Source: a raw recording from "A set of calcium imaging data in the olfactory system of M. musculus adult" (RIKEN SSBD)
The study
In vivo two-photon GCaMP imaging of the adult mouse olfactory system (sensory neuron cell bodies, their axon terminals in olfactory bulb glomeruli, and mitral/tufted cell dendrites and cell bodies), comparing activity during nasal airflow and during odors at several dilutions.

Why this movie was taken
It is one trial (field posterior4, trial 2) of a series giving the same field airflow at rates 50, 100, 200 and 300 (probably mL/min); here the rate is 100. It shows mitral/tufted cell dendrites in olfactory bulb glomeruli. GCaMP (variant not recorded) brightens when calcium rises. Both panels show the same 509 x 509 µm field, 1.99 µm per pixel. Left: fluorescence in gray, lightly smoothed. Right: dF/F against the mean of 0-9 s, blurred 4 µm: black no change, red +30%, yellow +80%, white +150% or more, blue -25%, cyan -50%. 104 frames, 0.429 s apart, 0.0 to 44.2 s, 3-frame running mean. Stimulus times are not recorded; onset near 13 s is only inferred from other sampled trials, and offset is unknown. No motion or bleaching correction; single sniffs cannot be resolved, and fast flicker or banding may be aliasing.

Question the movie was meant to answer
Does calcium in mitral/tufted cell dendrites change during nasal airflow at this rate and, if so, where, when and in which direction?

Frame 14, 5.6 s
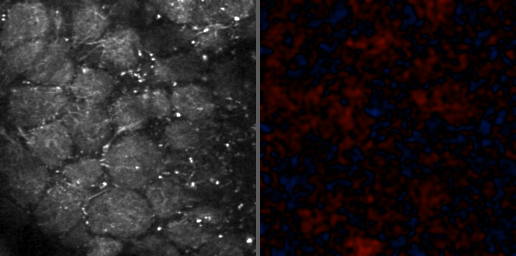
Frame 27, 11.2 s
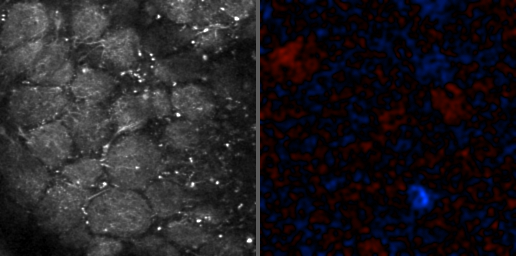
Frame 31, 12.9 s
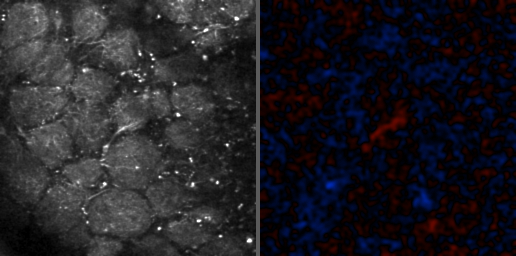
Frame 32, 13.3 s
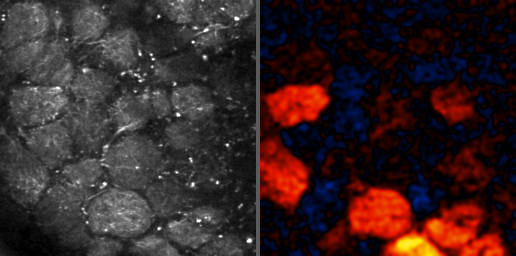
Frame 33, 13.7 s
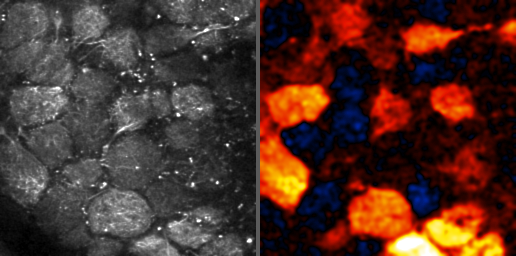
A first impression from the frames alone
The tufts that fire when airflow probably ends already fluctuate together before any stimulus. Seen: the inner lower-left and small lower-edge tufts are low together around 0.9-2.1 s. The loss at 2.1 s extends up into the small tuft above, outlining nearly the territory that rises at 24.9-28.3 s. Both main tufts are raised at about 5-7 s, though not in perfect step, are at or below baseline during the airflow response, rise together after 24 s, and are weakly raised again at about 35-39 s. Inference: these glomeruli may be a functional ensemble with shared sniff-linked, neuromodulatory or centrifugal drive. The second wave would then be the return of an intrinsic pattern that airflow interrupts, rather than simple rebound from inhibition. Focus change could also contribute, because the tufts are neighbours.

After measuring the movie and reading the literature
Pre-airflow flicker is mostly a shared background
Before the air puff, individual smell-processing glomeruli slowly brighten and dim, and the three said to flicker as a team do tend to move together, but most of that togetherness is shared with the whole imaged area, and what is left is no stronger than chance in six trials.

The claim that needs most care came out against itself: of the three pairs among the named tufts, 0 of 3 are coupled above chance before airflow once the field-wide signal is removed, though 2 of 3 are before removal. Three tests could not be run: there is no breathing trace, no airflow timing, and no second field or animal.

The movie shows dendritic tufts of mitral/tufted cells in 27 measured glomeruli. The flicker itself is seen and sound. Before airflow, tuft A ranges from -8.0% to +10.6% and tuft C from -14.0% to +17.2%. Pixel halves agree, and drift and focus predict under 0.1%. Tuft B barely moves and is less secure.

The tufts do rise and fall together in the raw traces: six-trial means 0.55, 0.54 and 0.34, near the top for pairs at that spacing. But the dip at the start is shared by 26 of 27 glomeruli here, and by 21-26 in the other five trials. With the mean of all glomeruli removed, the values are -0.02, 0.13 and -0.11. That correction can bias downward, so I repeated it with the three tufts left out of the mean: 0.15, 0.25 and 0.02, still not above chance pair by pair, although as a triplet they sit at the 94th percentile of compact triplets. Simulation shows that coupling of 0.5 would nearly always be found, but 0.3 only half the time. A strong ensemble is therefore excluded and a weak one is not.

The wider prediction fails too. Members of the later wave are not more correlated beforehand than other pairs (-0.033 against -0.034), and the pre-stimulus pattern hardly repeats between trials (0.115) while wave size does (0.80). A subset test of nine suppressed-then-raised tufts gave p 0.024, but with a mean correlation of only 0.02. The wave has its half-rise at 23.6-25.3 s in 18 of 18 tuft-trials, as an externally timed event would. That this is airflow offset is inferred, and its cause is untested; its height does not follow suppression depth (rho 0.08). Suppression itself is clear in A in 5 of 6 trials and in B and C in 4 of 6.

Bulb-wide, sniff-linked M/T signals in clean air are described in PMC3610170, and spontaneous glomerular transients in PMC8059884. Whether the field-wide signal here is sniff-linked is not testable. The probable source, Iwata et al. 2017, could not be opened. What is left is a post hoc link, in one field, between restlessness and suppression (rho -0.69), which may be trivial.

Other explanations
1. Weak ensemble of A, B, C (or A-C), about 0.15. For: raw r above; if the removed mean excludes A, B and C, r is 0.15, 0.25, 0.02, and the triplet is at the 94th percentile of 204 compact triplets (96th raw, 60th with all ROIs in the mean); AC 0.93 in 100_4; nine tufts that are both suppressed and later raised have slightly higher mutual r (0.02) than random draws from the suppressed set (p 0.024, uncorrected; the size is negligible). Against: p 0.40, 0.18, 0.63 for those same pairs, sign and lag change between trials. 
2. Strong ensemble with an intrinsic pattern that returns after airflow, the first reader's reading, about 0.03: against, power and wave timing above. 
3. Focus or motion for A and C, about 0.03. B is less secure: r 0.55 with the focus template in the main movie, though the predicted size is 0.07%. 
4. Rebound proportional to suppression: wave height is unrelated to suppression depth in 20 suppressed ROIs (rho 0.08, p 0.72). Rise above plateau does relate (rho -0.61), but the two share a term. Rebound as such is not excluded.

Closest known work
PMC3610170 (opened, passages), nearest: GCaMP2 in mouse M/T cells; sniff bursts correlate with signals across the whole bulb, in responding and non-responding areas, even in clean air. Same: a bulb-wide signal shared by glomeruli without odor. Differs: breathing was measured there and not here; no test of pre-stimulus pair correlation against a later wave in the passages read. 
PMC8059884 (opened, passages): spontaneous transients without odor in a glomerulus seen in both glutamate and MT calcium. Same: ongoing glomerular fluctuation. Differs: odor study, no between-glomerulus ensemble test in the passages read. 
PMC3166066 (opened, passages): rat bulb spontaneous firing survives olfactory-nerve block; bears on origin only. 
PMC3027679 (abstract only): nasal flow rate reshapes rat bulb odor responses. 
Left as new: only the numbers for this field, mostly negative.

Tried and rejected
Field correction by mean of all ROIs, by median, and by mean excluding A, B, C; ROIs at full and 0.75 scale: none gives a pair with p below 0.1 after correction; strongest is AC, 0.30, p 0.115, 94th percentile. Dropping 0, 3 or 6 starting frames: six-trial means AB 0.01 to -0.02, AC 0.20 to 0.13, BC -0.10 to -0.15. Lags: A relative to C 2.6, -2.1, 2.6, -0.4, -1.3, 2.6 s. Late window 30.9-44.2 s: AB -0.23, AC 0.10, BC 0.06. Distance: rho -0.06, p 0.25. Pre-stimulus correlation against similarity of suppression: r 0.109, p 0.03, uncorrected, too small to claim. First-draft statement that all three tufts are suppressed in every trial was too broad and is withdrawn (50_2 is within baseline variation). 
Processing: the 3-frame running mean and slow signals leave few independent samples and can inflate a single-trial r; the cross-trial permutation has the same smoothing. Stills were an excerpt; all 104 frames were used here. Subtracting a mean that contains the tufts biases r downward, hence the version excluding them.

